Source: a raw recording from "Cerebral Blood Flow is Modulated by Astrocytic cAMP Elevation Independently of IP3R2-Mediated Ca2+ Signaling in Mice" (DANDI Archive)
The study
Astrocytes wrap the brain's blood vessels. The authors ask whether a rise in astrocyte cAMP changes vessel diameter, and whether that needs calcium release through the IP3 receptor type 2 (IP3R2). They express bPAC, a bacterial enzyme that makes cAMP under blue light, in mouse cortical astrocytes by AAV.

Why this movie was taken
It is one of many recordings comparing IP3R2 wild-type and knockout mice given a blue-light pulse; nobody chose it for what it shows. This is an awake wild-type female, 15 weeks old, with bPAC. Somatosensory cortex is seen from above with a one-photon macroscope. Albumin-mScarlet labels blood plasma, so surface vessels are bright. Left: fluorescence. Right: smoothed change from the first 14 s, -5% (black) to +5% (white), mid-grey none. Bright lines along both walls mean widening, dark lines narrowing; one of each means movement. The 89.4 s excerpt has 150 frames, 0.6 s apart, each averaging three raw frames. Blue light: 14.2 to 15.2 s; dimming of all vessels then is a light-leak artefact. Sideways shifts were corrected and broad brightness changes divided out; slow, even vessel brightening can still come from background bleaching. Scale not recorded; the view may be rotated or mirrored.

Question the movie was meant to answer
Does the diameter of surface vessels change after the blue-light pulse, and if so in which vessels, in which direction and when?

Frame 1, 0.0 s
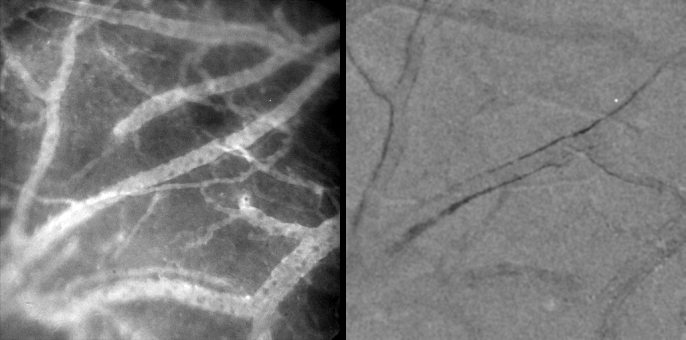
Pial vessels on the surface of awake mouse somatosensory cortex are filled with albumin-mScarlet, so the plasma outlines each lumen. Arterial smooth muscle sets the diameter of the surface arteries and so the blood supply below, while veins have little muscle and mostly drain. Astrocyte endfeet, unseen here, wrap the penetrating vessels and border the brain surface under the pial ones. bPAC will soon raise cAMP in those astrocytes, and the test is whether their signals relax or tighten the muscle. IP3R2 calcium release is intact in this animal.

No blue light has been given, yet calibre is already varying. The long diagonal vessel is about 3% narrower than its average over the first 14 s, with dark lines along both walls in its middle stretch, and the long vessel on the opposite flank is about 4% narrower. Most of the change lies at one wall of each, so some displacement probably contributes. A fine branch beside the diagonal one also darkens. Both large vessels are broad, mottled with dark specks and converge on a common trunk, so they are probably veins, whose thin walls would follow pressure and blood volume passively. No vessel can yet be called an artery with confidence. Any later widening must exceed this resting fluctuation.

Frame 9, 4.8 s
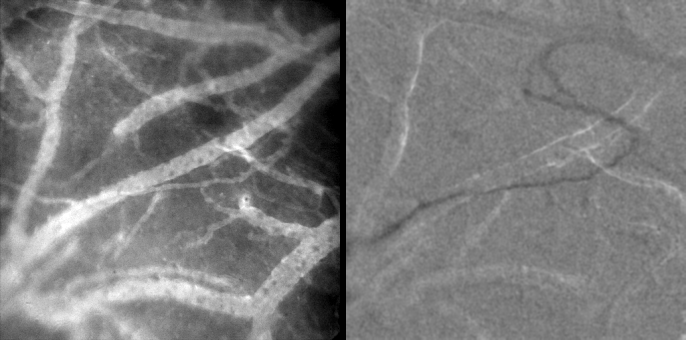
Still before any blue light, a slender surface vessel probably constricts. Its path darkens first along the lower stretch of the long diagonal vessel and beside it, clearly by 3.6 s, and by 4.2 to 4.8 s it is also dark where it crosses the diagonal vessel and loops beyond it. In so thin a lumen, narrowing would dim the whole width; fewer plasma-filled gaps between red cells could also contribute. An ordered change along one winding path suggests a smooth-muscle-driven arteriole, perhaps in spontaneous vasomotion or after an arousal-linked noradrenaline surge. Simple displacement would not follow every bend.

The probable veins go the other way. The diagonal vessel's dark walls fade abruptly between 1.8 and 2.4 s, and by 4.8 s it is about 3% wider than its early average, its two walls having moved outward by similar amounts. The opposite-flank vessel is about 4% wider, though its bright edge is mainly one-sided, so some brain movement probably contributes. Thin-walled veins refilling passively would explain the shared widening.

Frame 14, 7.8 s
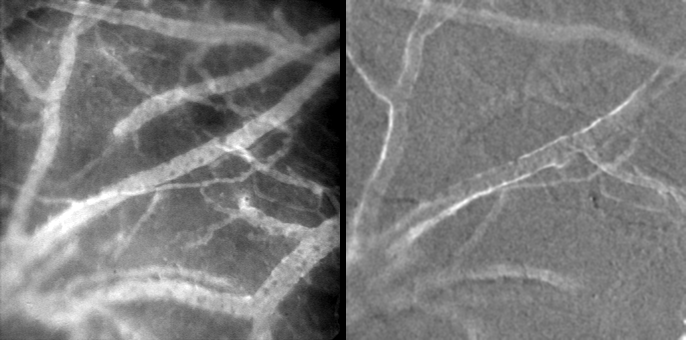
The slender arteriole regains its resting state without any blue light, and it does so in sequence. Its lower stretch, along the diagonal vessel, is fading by 5.4 to 6.0 s while the loops beyond the crossing are still dark; the whole path is near rest by 6.6 s, and parts are faintly bright by 7.8 s. A recovery that passes along the vessel within about two seconds fits brief smooth-muscle contraction and relaxation, as in vasomotion or a passing arousal surge, though a transient fall in plasma filling would look similar in so thin a lumen.

The probable veins widen in two steps, also without light. At 5.4 s the diagonal and opposite-flank vessels are about 4% and 5% wider than their early average, with both diagonal walls displaced outward. They are nearly back at 6.0 s, then widen again from 7.2 s to about 5% and 7% at 7.8 s. One wall now moves much more than the other, and fine structures gain paired light and dark edges, so brain movement adds to the picture, but displacement alone would not raise the width of both vessels.

The broad, blurred vessel at the far margin brightens across its whole width, most at 6.0 to 6.6 s. Without distinct wall lines, its calibre cannot be judged.

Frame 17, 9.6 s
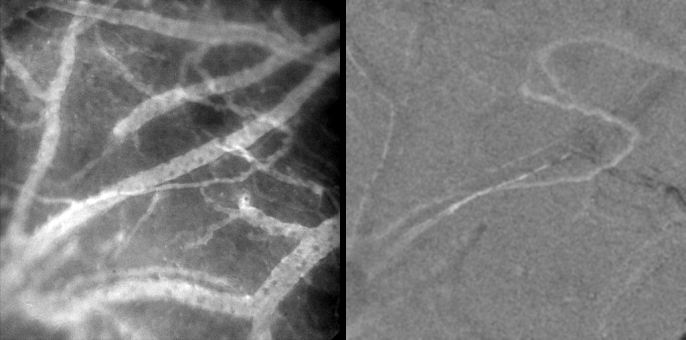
The probable veins reach the peak of a distinct distension and then empty, still without blue light. At 8.4 s the diagonal vessel is about 6% wider than its average over the first 14 s and the opposite-flank vessel about 10%; by 9.6 s both are within 2%. One wall of each moves more than the other, so tissue shift rides on the swelling, but width itself rises in both connected vessels together. Passive filling from a brief change in venous pressure or blood volume would explain it, and it sets the resting range that any light response must exceed.

The slender arteriole fills or slightly dilates as the veins empty. Parts of it are bright at 7.8 to 8.4 s and fade at 9.0 s; at 9.6 s it brightens along the path that darkened at 4.8 s, beside the diagonal vessel, across it and around the looping branch, so the full path rests on one time point. Constriction followed by filling along one winding vessel fits spontaneous vasomotion, although more plasma between red cells would look similar. A branch near the crossing turns dark as the diagonal vessel empties, so it may drain into it.

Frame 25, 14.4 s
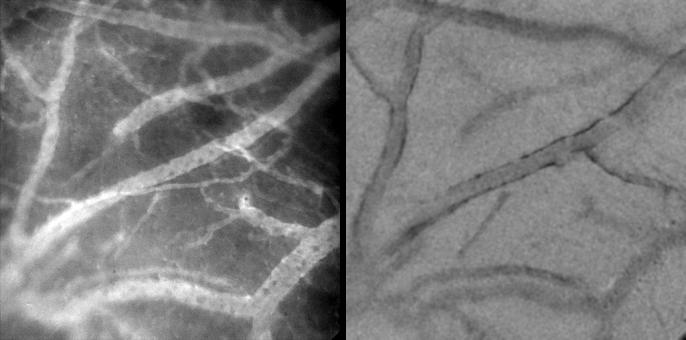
The slender arteriole brightens a second time before the pulse, and the change travels along it. At 10.2 s only its loops keep a trace of the earlier brightening. At 11.4 s the lower stretch along the diagonal vessel brightens, by 12.0 s the stretch beside it, by 12.6 s the whole path, and at 13.2 s the loops remain bright while the stretch beside the diagonal fades. The loops lag that stretch by about 0.6 s, the same order as in the earlier constriction. A heartbeat pressure pulse would cross the field far faster, and tissue movement would not run in order along the bends. Spreading smooth-muscle tone fits: in awake mice, stimulus-evoked dilation travels along pial arteries at about 1.15 mm/s [PMC7481125], though the missing scale prevents a direct comparison and a moving change in plasma filling remains possible.

Meanwhile the long diagonal vessel and the opposite-flank vessel narrow, to about 5% and 6% below average at 13.8 s. Dark lines appear along both walls from 12.0 to 12.6 s and persist, which sideways movement alone would not give. Passive venous emptying is the likely reason.

At 14.4 s blue light is on and bPAC should be starting to make cAMP, but the dimming inside all the large vessels is light leak. The paired wall lines predate the light, so neither shows a response yet.

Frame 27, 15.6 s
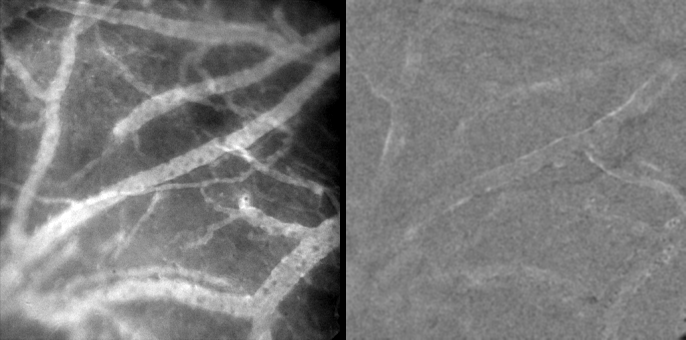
No vessel yet shows a clear response to the light. bPAC has just finished its one-second exposure. In other work its activated state decays over seconds, so astrocyte cAMP may still be rising, but any signal to smooth muscle would need further steps.

The light-leak dimming is weaker at 15.0 s and gone by 15.6 s. The long diagonal vessel's paired dark lines break up at 15.0 s, so its slight narrowing before the pulse did not last. By 15.6 s one wall is bright along much of its length while the other is mostly neutral, and the opposite-flank vessel is also mainly one-sided. This fits refilling combined with tissue movement better than clear widening.

The slender arteriole is at most faintly dark near the crossing, within its resting range. The neighbouring branch flips from dark to bright, again opposite to the arteriole, so displacement or focus may contribute to both signals.

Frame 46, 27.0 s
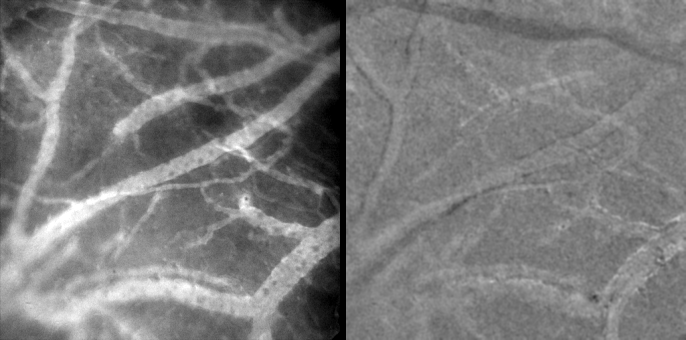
About twelve seconds after the pulse, no surface vessel shows a sustained calibre change. The slender arteriole gives another brief swing: its looping branch and the stretch crossing the diagonal vessel brighten across their width at 25.2 s, but are nearly back to rest by 27.0 s. Beside the diagonal vessel, its path stays only faintly bright. The brightening along the whole path is no stronger than at 9.6 and 12.6 s, before the light. Brief smooth-muscle relaxation or a change in plasma filling could explain it.

The diagonal and opposite-flank vessels narrow by about 3% and then refill to 2 to 3% above average, with dark lines on both walls at 17.4 s and bright ones at 21.6 s. They narrow again, to 3 to 5% below, at 24.6 s. These reversals are smaller than the swings before light and fit passive venous volume better than an astrocyte-driven trend. The branch near the crossing follows the diagonal vessel in both directions, so it is probably its tributary.

Broad vessels near the opposite margin gradually brighten, which background bleaching could explain.

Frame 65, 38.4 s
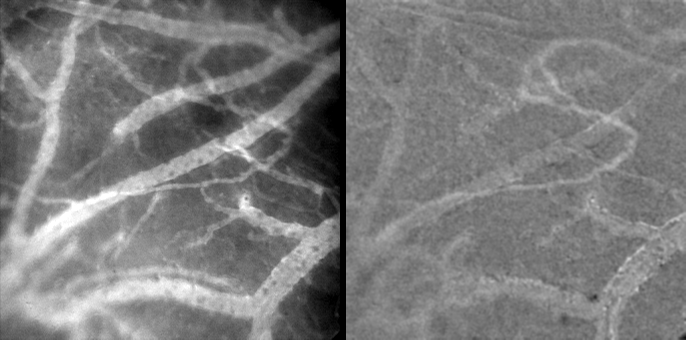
The slender arteriole fills or slightly dilates along its whole visible length, about 24 seconds after the pulse began. At 32.4 s it is slightly dark where it crosses the diagonal vessel, and at 34.8 s near rest. By 36.6 s the crossing and the looping branches beyond it brighten weakly. At 37.8 s the lower stretch and the part beside the diagonal vessel are brightest, and at 38.4 s the signal peaks around the loops. Movement would not brighten the full width of a path that curves through so many directions, and the order repeats the one seen before light. Spreading smooth-muscle relaxation is a reasonable reading, although more plasma filling remains possible.

The delay would fit a slow astrocyte cAMP signal to muscle, but an arousal change or spontaneous vasomotion could do the same, and the signal is only slightly stronger than the largest one before light. Earlier swings faded within seconds, so persistence is the test. The diagonal and opposite-flank vessels stay within about 4% of average, so they show no matching widening.

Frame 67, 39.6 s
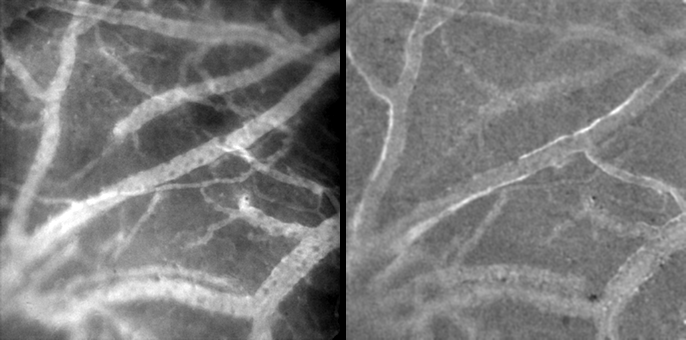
The slender arteriole fails the persistence test: its brightening passes along the vessel and is gone within about a second. At 39.0 s the stretch beside the diagonal vessel is near rest while the farthest loop is still bright, and by 39.6 s only a trace remains. This is a travelling swing of the kind seen before light, so a lasting astrocyte-driven dilation looks unlikely. Briefly relaxing and tightening smooth muscle or a moving change in plasma filling would fit; a whole-field movement or pressure pulse would not end in order along the path.

As the arteriole fades, the probable veins fill. The diagonal vessel, the opposite-flank vessel and the branch near the crossing brighten at 39.0 s and more at 39.6 s, when the two large vessels are about 5% and 6% wider than average. Nearly all of the diagonal's change above the crossing is at one wall, so tissue shift contributes, but no dark line marks the opposite wall, so movement alone is insufficient.

Veins widened before the light as well. Blood volume may shift between arteries and compressible veins within the closed skull, but that is a guess.

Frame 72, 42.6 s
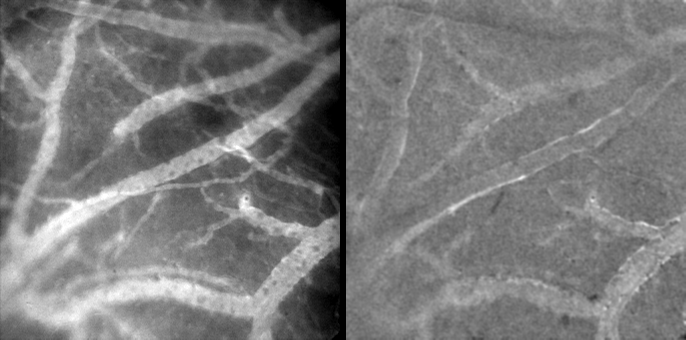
The probable veins hold a slight distension for about three seconds, the clearest both-wall widening since the pulse, then largely lose it. The diagonal vessel brightens along both walls from 40.2 to 42.0 s and is about 8% wider than average at 41.4 s; the opposite-flank vessel, bright mainly on one wall at first, becomes bright on both and reaches about 10%. The branch near the crossing and another fine branch beside the diagonal also fill, so a connected drainage bed swells together; one-sided movement would not do this. The size matches the swelling at 8.4 s, before any light, so it need not be a response.

By 42.6 s only 2 to 3% remains. That speed suggests passive emptying, with some brain or focus shift, since the fine branch turns partly dark. A brief body movement that raised venous pressure could explain both, but that is a guess.

The slender arteriole stays near rest, so nothing here shows astrocyte-driven arterial dilation.

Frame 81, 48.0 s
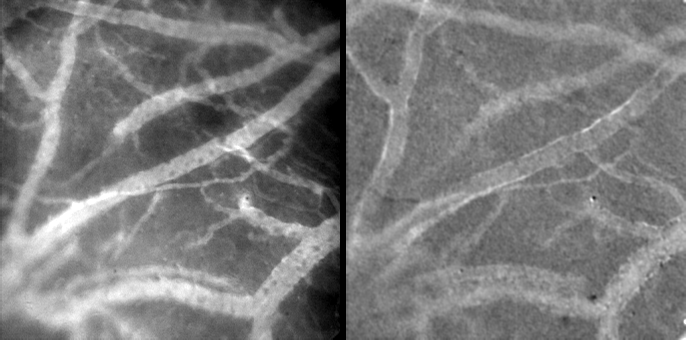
The probable veins empty and refill, while the slender arteriole shows another brief travelling swing. By 43.2 s the diagonal vessel, its tributary near the crossing and the fine branch beside it turn neutral or dark, so the distension ends. At 45.6 s the arteriole brightens across its width, along the diagonal's lower stretch, beside it, across it and into the loops, while the opposite-flank vessel has dark lines on both walls and is about 5% narrower than average. By 46.2 s the loops and the stretch beyond the crossing are brightest, and by 46.8 s the stretch beside the diagonal is faintly dark.

The veins then fill from 46.8 to 48.0 s: the opposite-flank vessel brightens along both walls, the diagonal along both in its lower stretch, and the tributary with them, for a widening of 3 to 4%.

The arteriole's change again reaches the loops last, as before the light. Spreading smooth-muscle tone or moving plasma filling fits this order better than a pressure pulse. An astrocyte signal that reset arterial calibre should hold it longer. Veins narrowing while the arteriole fills could mean that blood volume shifts between compartments, but that is a guess.

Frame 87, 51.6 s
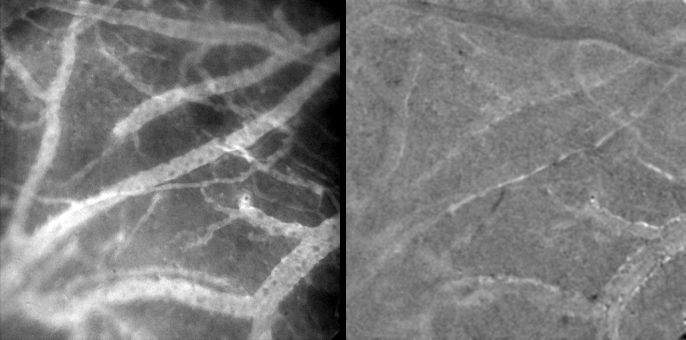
The probable veins undergo their clearest widening since the pulse, but it does not last. From 48.0 s both walls of the diagonal vessel brighten progressively; at 50.4 s it is about 9% wider than average and the opposite-flank vessel about 11%, with the tributary near the crossing filling too. By 51.6 s both are within about 1% and only broken, mainly one-sided lines remain. Paired walls across connected vessels argue against movement alone and fit passive distension, perhaps from a brief rise in venous pressure. A slow build and faster loss, about 35 s after the pulse, resembles the 42 s episode, and the size barely exceeds the swelling at 8.4 s before light, so a lasting astrocyte effect is not shown.

The slender arteriole brightens first along its lower stretch at 48.0 s and around its loops at 48.6 s, and is near rest by 49.8 s, before the veins peak. At 48.6 s its loops run up to the blurred, broad vessel at the far margin, which is bright then and dark by 51.0 s. That vessel was also brightest at 6.0 to 6.6 s, when the arteriole was recovering from being dark, so the overlap does not show that one feeds the other.

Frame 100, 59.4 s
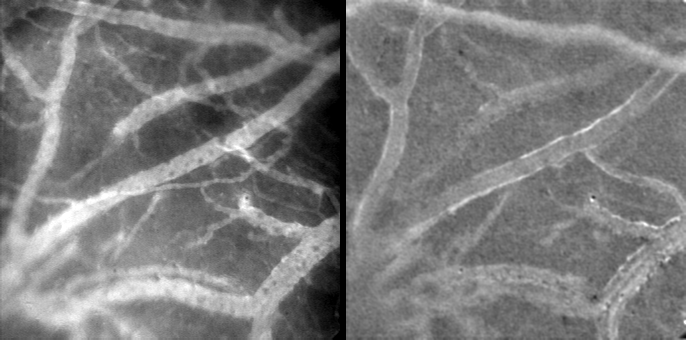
The slender arteriole now stays fuller for about five seconds, longer than any earlier swing, and the probable veins distend as it returns to rest. Its path is bright at 52.2 to 52.8 s, dips at 53.4 s, and stays clearly above rest from 54.0 to 57.6 s before fading by 59.4 s. Relaxing smooth muscle would hold a signal for seconds in this way, as would a longer rise in plasma filling; a single travelling swing would not. About 38 s after the pulse began, this start does not separate astrocyte cAMP from vasomotion or arousal.

The veins first narrow while the arteriole is full. The diagonal and opposite-flank vessels are about 3% and 7% below average at 54.6 s; the diagonal's dark line is mainly on one wall, so some tissue shift is added. By 59.4 s the diagonal, its tributary, and the opposite-flank vessel with its side branch are bright along both walls and the two large vessels are about 4% wider, so a connected bed widens passively. Whether this lasts is untested.

The broad far-margin vessel is partly dark at 52.8 s when the loops are bright, and bright at 59.4 s when they are neutral, so it does not follow the arteriole.

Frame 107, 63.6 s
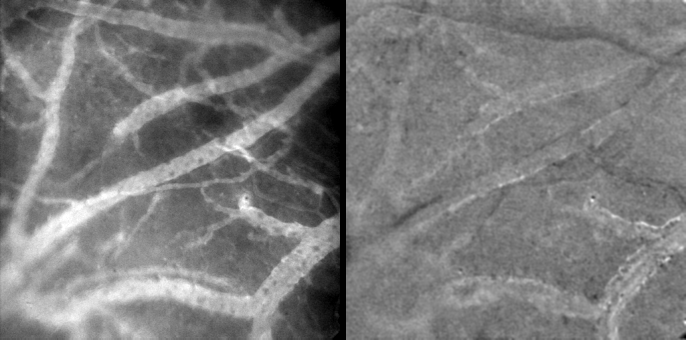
The probable veins stay distended for about three seconds and then empty, so the widening seen at 59.4 s does not last. The diagonal vessel is about 8% wider than average and the opposite-flank vessel about 10% at 61.8 s, when the tributary is bright on both walls, which favours real passive widening. By 63.0 s the signal has weakened, and by 63.6 s the tributary is dark and the large vessels are back near average, with a dark wall at one end of the diagonal. Such slow filling and fast loss repeats the 42 s and 50 s episodes, and suggests venous pressure or blood-volume shifts, with cAMP-driven tone unlikely.

Tissue movement certainly adds to it: at 60.6 to 61.2 s fine structures gain paired light and dark edges, and the large vessels widen mainly at one wall as their centres shift.

The slender arteriole darkens in pieces around the crossing and loop at 60.0 to 61.2 s, then returns to rest there by 61.8 s. Slight narrowing cannot be separated from displacement, and no arterial dilation persists.

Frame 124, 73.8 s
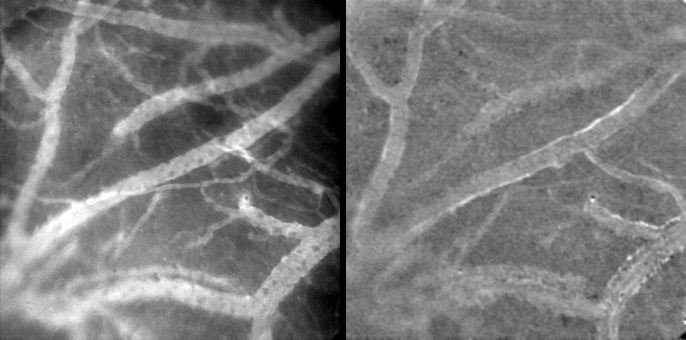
The slender arteriole dips and then shows its longest brightening so far, about 51 s after the pulse began, but again returns to rest. At 64.2 s it is dark along the diagonal's lower stretch, beside it and into the first loop. By 65.4 s its whole path is bright; the signal peaks at 66.6 to 67.2 s, declines to about half by 70.2 s, holds there to 72.0 s and is gone by 73.2 to 73.8 s. Nearly seven seconds of signal with a gradual fade fits smooth muscle relaxing after a brief constriction better than a passing swing, although a slow rise in plasma filling remains possible. Its peak barely exceeds those before the light; its duration is what differs, and one episode does not implicate astrocyte cAMP.

The probable veins follow a different course. They are about 2% wide at 65.4 s, then narrow while the arteriole is full: the diagonal and opposite-flank vessels are 4% and 5 to 6% below average at 68.4 s, with dark lines along their walls, and the tributary darkens too. By 73.8 s all three are bright along both walls, a refilling of 4 to 5%, as the arteriole reaches rest. Veins emptying while the arteriole fills would suit blood volume shifting between compartments, though the brief joint filling at 65.4 s shows the exchange is not strict.

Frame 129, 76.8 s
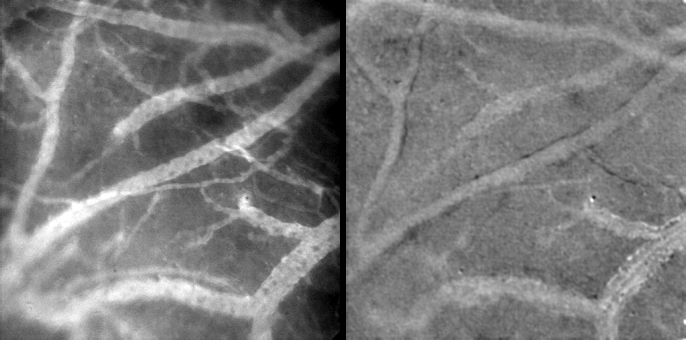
The probable veins lose their distension and swing below resting calibre, about a minute after the pulse. The diagonal vessel and its tributary stay full to 74.4 s, drop sharply by 75.0 s, reach near rest at 75.6 to 76.2 s, and darken along their edges by 76.8 s. The opposite-flank vessel and its side branch follow the same course. At 76.8 s the diagonal is about 3% and the opposite-flank vessel about 6% below average, and both walls of each lie inward of their resting place, so the narrowing is real even where one wall's dark line dominates. Emptying over about two seconds across a connected bed fits passive drainage after a pressure or volume rise, and the depth is within the range seen before light.

The slender arteriole fills weakly as the veins empty, clearest beside the diagonal vessel and at the crossing at 76.2 s, and its loops have faded by 76.8 s. That is within its pre-light range, so no astrocyte-driven dilation is evident. The even brightening inside the broad lumens could be background bleaching.

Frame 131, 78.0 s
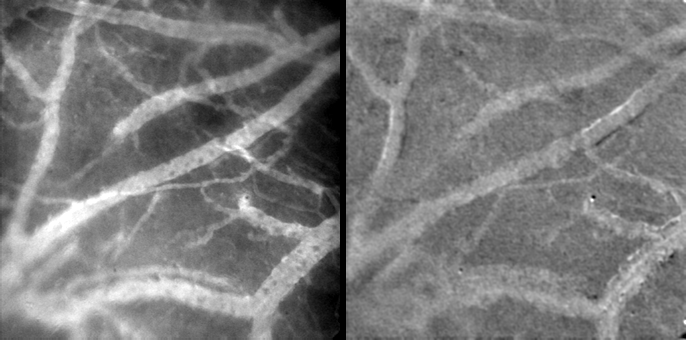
The probable veins do not keep the narrowing seen at 76.8 s, and tissue movement dominates what follows. By 77.4 s the tributary near the crossing has lost its dark line, and by 78.0 s the diagonal and opposite-flank vessels are within about 1% of average width. At 78.0 s the diagonal's stretch above the crossing has one bright wall facing one dark wall, and the opposite-flank vessel shows a similar, weaker pair: both walls of each have moved the same way, so the vessels have shifted sideways without a clear change in calibre.

Some refilling probably accompanies the shift. The tributary turns from dark to bright along most of its length, and the fine branch beside the diagonal brightens across its width.

The slender arteriole begins to fill at its lower end. The stretch along the lower diagonal brightens from 77.4 s and the part beside the diagonal by 78.0 s, while the loops beyond the crossing stay at rest. Sideways shift of the overlapping vein may add to the lower signal. Beginning at that end is the usual order, so nothing here suggests a lasting response to astrocyte cAMP.

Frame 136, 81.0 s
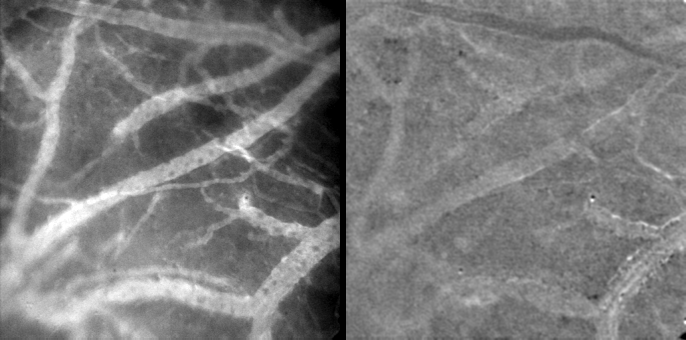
The diagonal vessel, a probable vein, fills again and empties, peaking around 65 s after the pulse. Its lower stretch brightens sharply along one wall from 78.6 s, most at 79.2 to 79.8 s, then fades by 81.0 s. Above the crossing it is about 4% wider than average at 79.8 s, nearly all at one wall, so slight widening is added to a tissue shift that dominated at 78.0 s. The opposite-flank vessel's one-sided line fades by 80.4 s, and the tributary is mostly near rest by 81.0 s, fitting shared venous drainage and tissue resettling.

The slender arteriole's filling passes along its path. The lower and beside stretches are bright at 78.6 s, the far loops brighten distinctly at 79.2 s as the stretch beside the diagonal fades, and the loops are faint by 79.8 s. A brief travelling swing, as before the light, explains this better than a held change in muscle tone.

The broad far-margin vessel dims across its width at 81.0 s. It is blurred and shows no wall lines, so a focus or filling change cannot be told from constriction. No lasting astrocyte-driven change appears.

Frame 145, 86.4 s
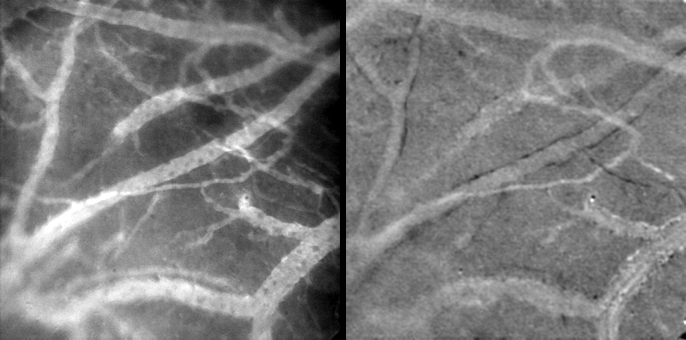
The slender arteriole now gives its strongest and steadiest brightening so far, about 70 s after the pulse. Its lower stretch and the part beside the diagonal brighten at 82.2 s, the loops follow at 82.8 s, and the whole path is still bright at every time point shown through 86.4 s. The average signal is about one and a half times the largest before light. Holding for four seconds fits smooth-muscle relaxation better than a passing swing, yet the stretch beside the diagonal becomes brighter without measurably broadening, so more plasma filling is at least as possible as dilation. The late onset and earlier swings make vasomotion or an arousal shift at least as likely as astrocyte cAMP.

The probable veins go the other way. The diagonal vessel is slightly full at 82.2 to 82.8 s, then dark lines appear by 84.0 s, weaken at 85.2 s and flank both walls by 86.4 s; its tributary follows. At 86.4 s the diagonal is about 5% and the opposite-flank vessel about 7% below average, with both walls inward in each, so this is real narrowing, probably passive emptying as the arteriole fills. The same pairing was seen before light at 12.6 to 13.8 s.

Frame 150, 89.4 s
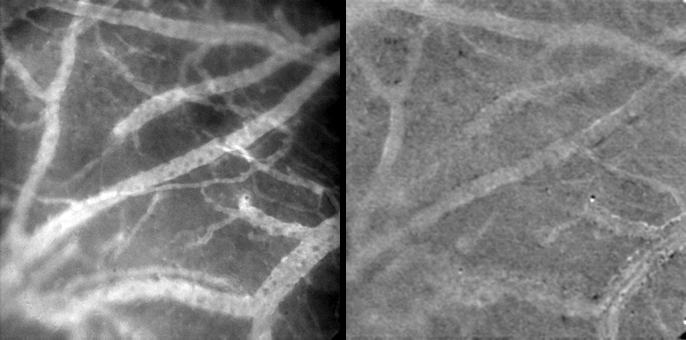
The slender arteriole's strongest brightening ends, having lasted about five seconds. Its whole path is still bright at 87.0 s, weaker at 87.6 s and fainter at 88.2 s; by 89.4 s the stretch beside the diagonal is at rest while the far loops keep a trace. This two-second fade, again ending last in the loops, fits smooth muscle regaining tone, probably in vasomotion or after an arousal shift, though falling plasma filling could look similar.

The probable veins stay narrow until the arteriole fades. The diagonal and opposite-flank vessels are still about 3 to 5% below average at 88.2 to 88.8 s and within about 1% at 89.4 s. The tributary goes from dark to faintly bright, dark again at 88.2 to 88.8 s, then bright at 89.4 s. This fits passive volume change, with small, quick reversals from tissue shift on top. The broad far-margin vessel stays bright as the loops fade, so it does not follow the arteriole.

By the end, 75 s after the pulse began, no surface vessel has held a new calibre. The arteriole's later swings are longer than those before light and the last is stronger, but this single trial cannot attribute them to astrocyte cAMP.

